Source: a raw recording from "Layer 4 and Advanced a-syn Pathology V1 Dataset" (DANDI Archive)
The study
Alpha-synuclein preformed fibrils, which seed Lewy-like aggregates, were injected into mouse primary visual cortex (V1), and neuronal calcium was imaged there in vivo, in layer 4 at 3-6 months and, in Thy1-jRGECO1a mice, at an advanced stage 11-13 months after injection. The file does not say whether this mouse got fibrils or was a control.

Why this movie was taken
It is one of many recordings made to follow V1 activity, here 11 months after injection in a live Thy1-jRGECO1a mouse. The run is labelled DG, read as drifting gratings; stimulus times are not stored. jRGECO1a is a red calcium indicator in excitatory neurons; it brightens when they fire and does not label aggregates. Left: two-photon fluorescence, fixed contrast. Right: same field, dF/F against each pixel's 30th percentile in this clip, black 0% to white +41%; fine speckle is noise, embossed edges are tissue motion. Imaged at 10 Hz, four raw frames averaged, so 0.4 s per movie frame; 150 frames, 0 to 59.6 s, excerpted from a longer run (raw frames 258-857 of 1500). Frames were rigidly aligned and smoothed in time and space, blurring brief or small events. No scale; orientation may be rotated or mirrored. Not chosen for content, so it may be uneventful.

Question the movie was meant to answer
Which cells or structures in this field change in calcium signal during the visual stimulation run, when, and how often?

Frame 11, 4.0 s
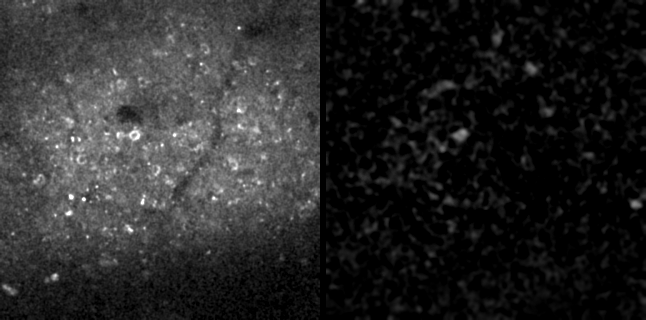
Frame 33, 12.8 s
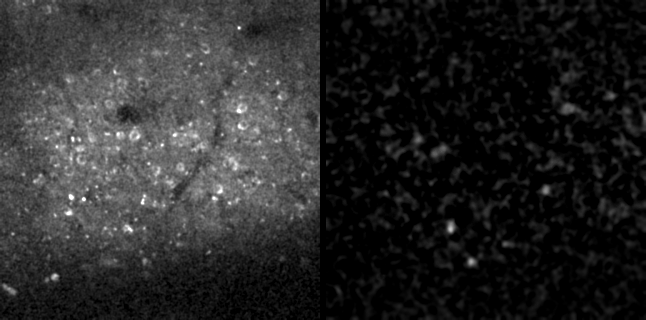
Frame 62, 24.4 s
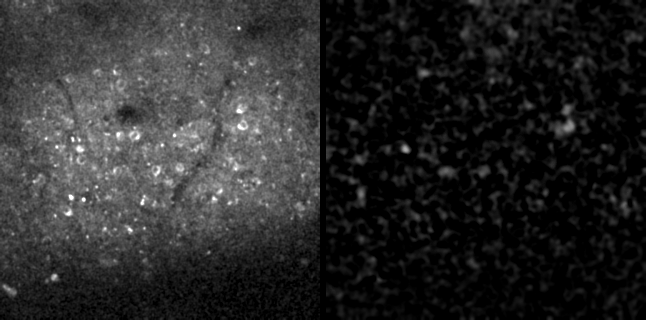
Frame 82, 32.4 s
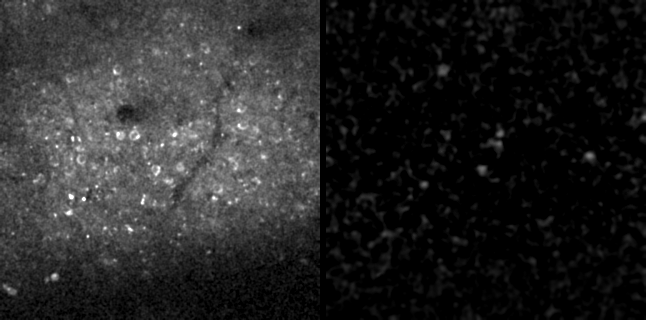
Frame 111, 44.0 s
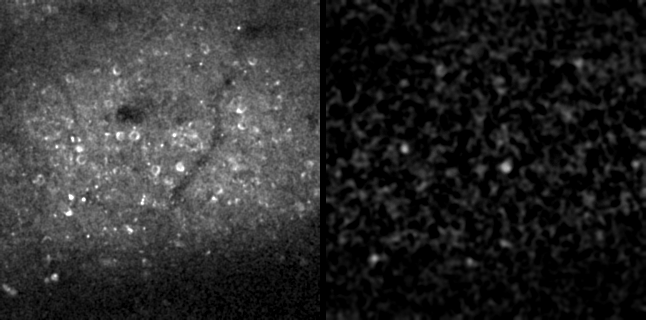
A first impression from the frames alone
The supposedly unlocked neighbour fires its main bouts in the half-cycle opposite the population peak. Seen: its three strongest bouts (8.4 to 8.8, 19.2 to 21.6 and 40.4 to 40.8 s) all include the interval 0.4 to 0.8 s into the 4 s cycle, roughly opposite the common peak at 2.8 s. The first and third are also 32 s apart. This qualifies my summary statement that it keeps no fixed place. Weaker signals at 15.2 and 22.0 s fall at other phases. Inference: adjacent V1 neurons may prefer opposite halves of the trial, for example stimulus against blank, or onset against offset. Three bouts are too few for certainty.

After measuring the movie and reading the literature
Neighbour cell shows no consistent opposite-phase firing
A nerve cell that seemed to fire opposite to its neighbours in a 4-second visual cycle fired in that window in only 3 of 15 cycles, and was about as active in a recording without the stimulus.

What could not be run comes first: no stimulus log, no full 150 s recording and no second grating run of this field are available, so whether this cell answers particular gratings is untested. The claim concerns one cell in 15 cycles.

The first reader proposed that a V1 neuron beside a ring-shaped soma fires its three strongest bouts opposite the population peak of a 4 s cycle. The cycle is real: field brightness and mean cell signal peak at 4.0 s here, and not in the spontaneous run of the same field. Fifty of 80 ROIs lock to it, at phases of about 0.5 to 3.5 s.

The bouts are real as well. The soma brightens in the raw panel, the ring neighbour does not follow (r = -0.18) and the image is steady. But the ranking was wrong: the bout at 10.8 s, on the population peak, exceeds that at 40.8 s in 20 of 20 analysis settings. Three of six peaks lie near the opposite phase and three of six in the common half. The cell is active in the opposite window in 3 of 15 cycles and in the common one in 2 of 15.

Phase-vector, directed-window and bout-replacement tests find no locking (p = 0.31 to 0.38), while the ring cell passes at p < 0.001. These tests would nearly always find a response in 6 of 15 cycles, but often miss one in 3 of 15. Chance coincidence is easy: with no stimulus, 7 of 26 ROIs have their top three peaks within 0.8 s of each other at a 4 s period. This cell is also above 15% in 27 of 150 spontaneous frames, against 23 of 150 here.

Some measurements go the other way. The cell is slightly lower in the common window (-2.6%, p about 0.10). Its three bouts are 3, 5 and 8 cycles apart, the lags at which the population pattern tends to repeat, and two ROIs co-fire with it only in the grating run. Yet the forecast bout at 52 s is missing (in a dim stretch), and its 32 s repeatability is -0.07 against 0.57 for the ring cell. A sparse, selective late response is possible, not shown.

Best reading: no consistent phase, in a field where neighbours are driven. Untuned cells with like activity in grey and grating, and variable trials, are described in mouse V1 (PMC5955581), so nothing is left as new. The injection group is unknown; nothing here bears on synuclein. The dataset's paper was not found. The reader's earlier statement that the cell keeps no fixed place should stand.

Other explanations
(1) N answers one or two conditions, late or at offset, unreliably. For: the 3/5/8-cycle spacing, the co-firing ROIs, low power at 3 of 15 cycles. Against: 1 of 2 forecast 32 s repeats occurs (8.4 to 40.4 s yes; 20.0 to 52.0 s no, -8%, though the whole field is dim then); the in-phase 10.8 s bout does not repeat at 42.8 s (4%). About 20%.

(2) N consistently prefers the opposite half-cycle. Against: all locking tests, silent in 12 of 15 such windows. About 2%.

(3) Motion, focus or neuropil artefact. Against: shift under 0.4 px, ring cell does not follow (r = -0.18), neuropil factor immaterial. About 3%.

(4) Indicator decay carrying in-phase firing over. Published half-decay 110-180 ms (PMC6181368), too short for 2-3 s bouts; smoothing adds under 1 s. Unlikely as the main cause, though the 7.2 and 19.2 s onsets follow population peaks.

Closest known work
Nearest: PMC5955581 (opened, passages read): L2/3 mouse V1, gratings 5 s and grey 3 s; 3023 of 4535 cells responded above grey, untuned cells had nearly identical response distributions in grey and grating, and tuned cells were highly variable across trials. Same: a cell active regardless of stimulus among driven cells. Differs: other indicator, no fibrils, many trials. Nothing is left as new.

PMC4974656 (opened, passages read): diverse local tuning with weak clustering (length constant about 38 um); does not address trial halves.

PMC4537103 (opened, passages read): delayed V1 reactivation after brief grating flashes, about 2 s long; a precedent for rival 1, but not evident in LFP for flashes over 200 ms.

PMC8643497 (opened, passages read): striatal fibrils raised spontaneous activity in S1; different area, no gratings, and the group here is unknown.

PMC6181368 (opened, passages read): indicator kinetics and grating responses.

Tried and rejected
ROI radius 3-6 px and neuropil factor 0-1.3: ranking and non-significance unchanged. Fixed 32 s repeat for N: not found. Random placement of bouts of 2, 7 and 2 frames shares a phase bin in 22% of draws.

Population repeat lags, tested by cycle permutation and kept after removing N and its partners: lag 3 and 8 p < 0.001, lag 5 p = 0.03. In the other grating run of this mouse: lag 5 p = 0.041, lag 8 p = 0.037, lag 3 p = 0.21. None of these three lags in the spontaneous run or in the other two mice (lag 3 p = 0.09 in both). Not corrected for nine lags; some other lags also pass (lag 1 in the spontaneous run, lag 2 in one mouse), so the permutation test also picks up slow or other structure.

Processing: a 60 s excerpt holds 15 of about 37 cycles, which is what makes three bouts look like a rule. Four-frame averaging plus 1-2-1 smoothing widens bouts and blurs onsets by under 1 s. About 7% of pixels around N reach the display ceiling, which could flatten the tallest bouts, but the 10.8 over 40.8 s order holds in both panels. The 30th-percentile baseline does not affect phase. None of these would create the bouts.

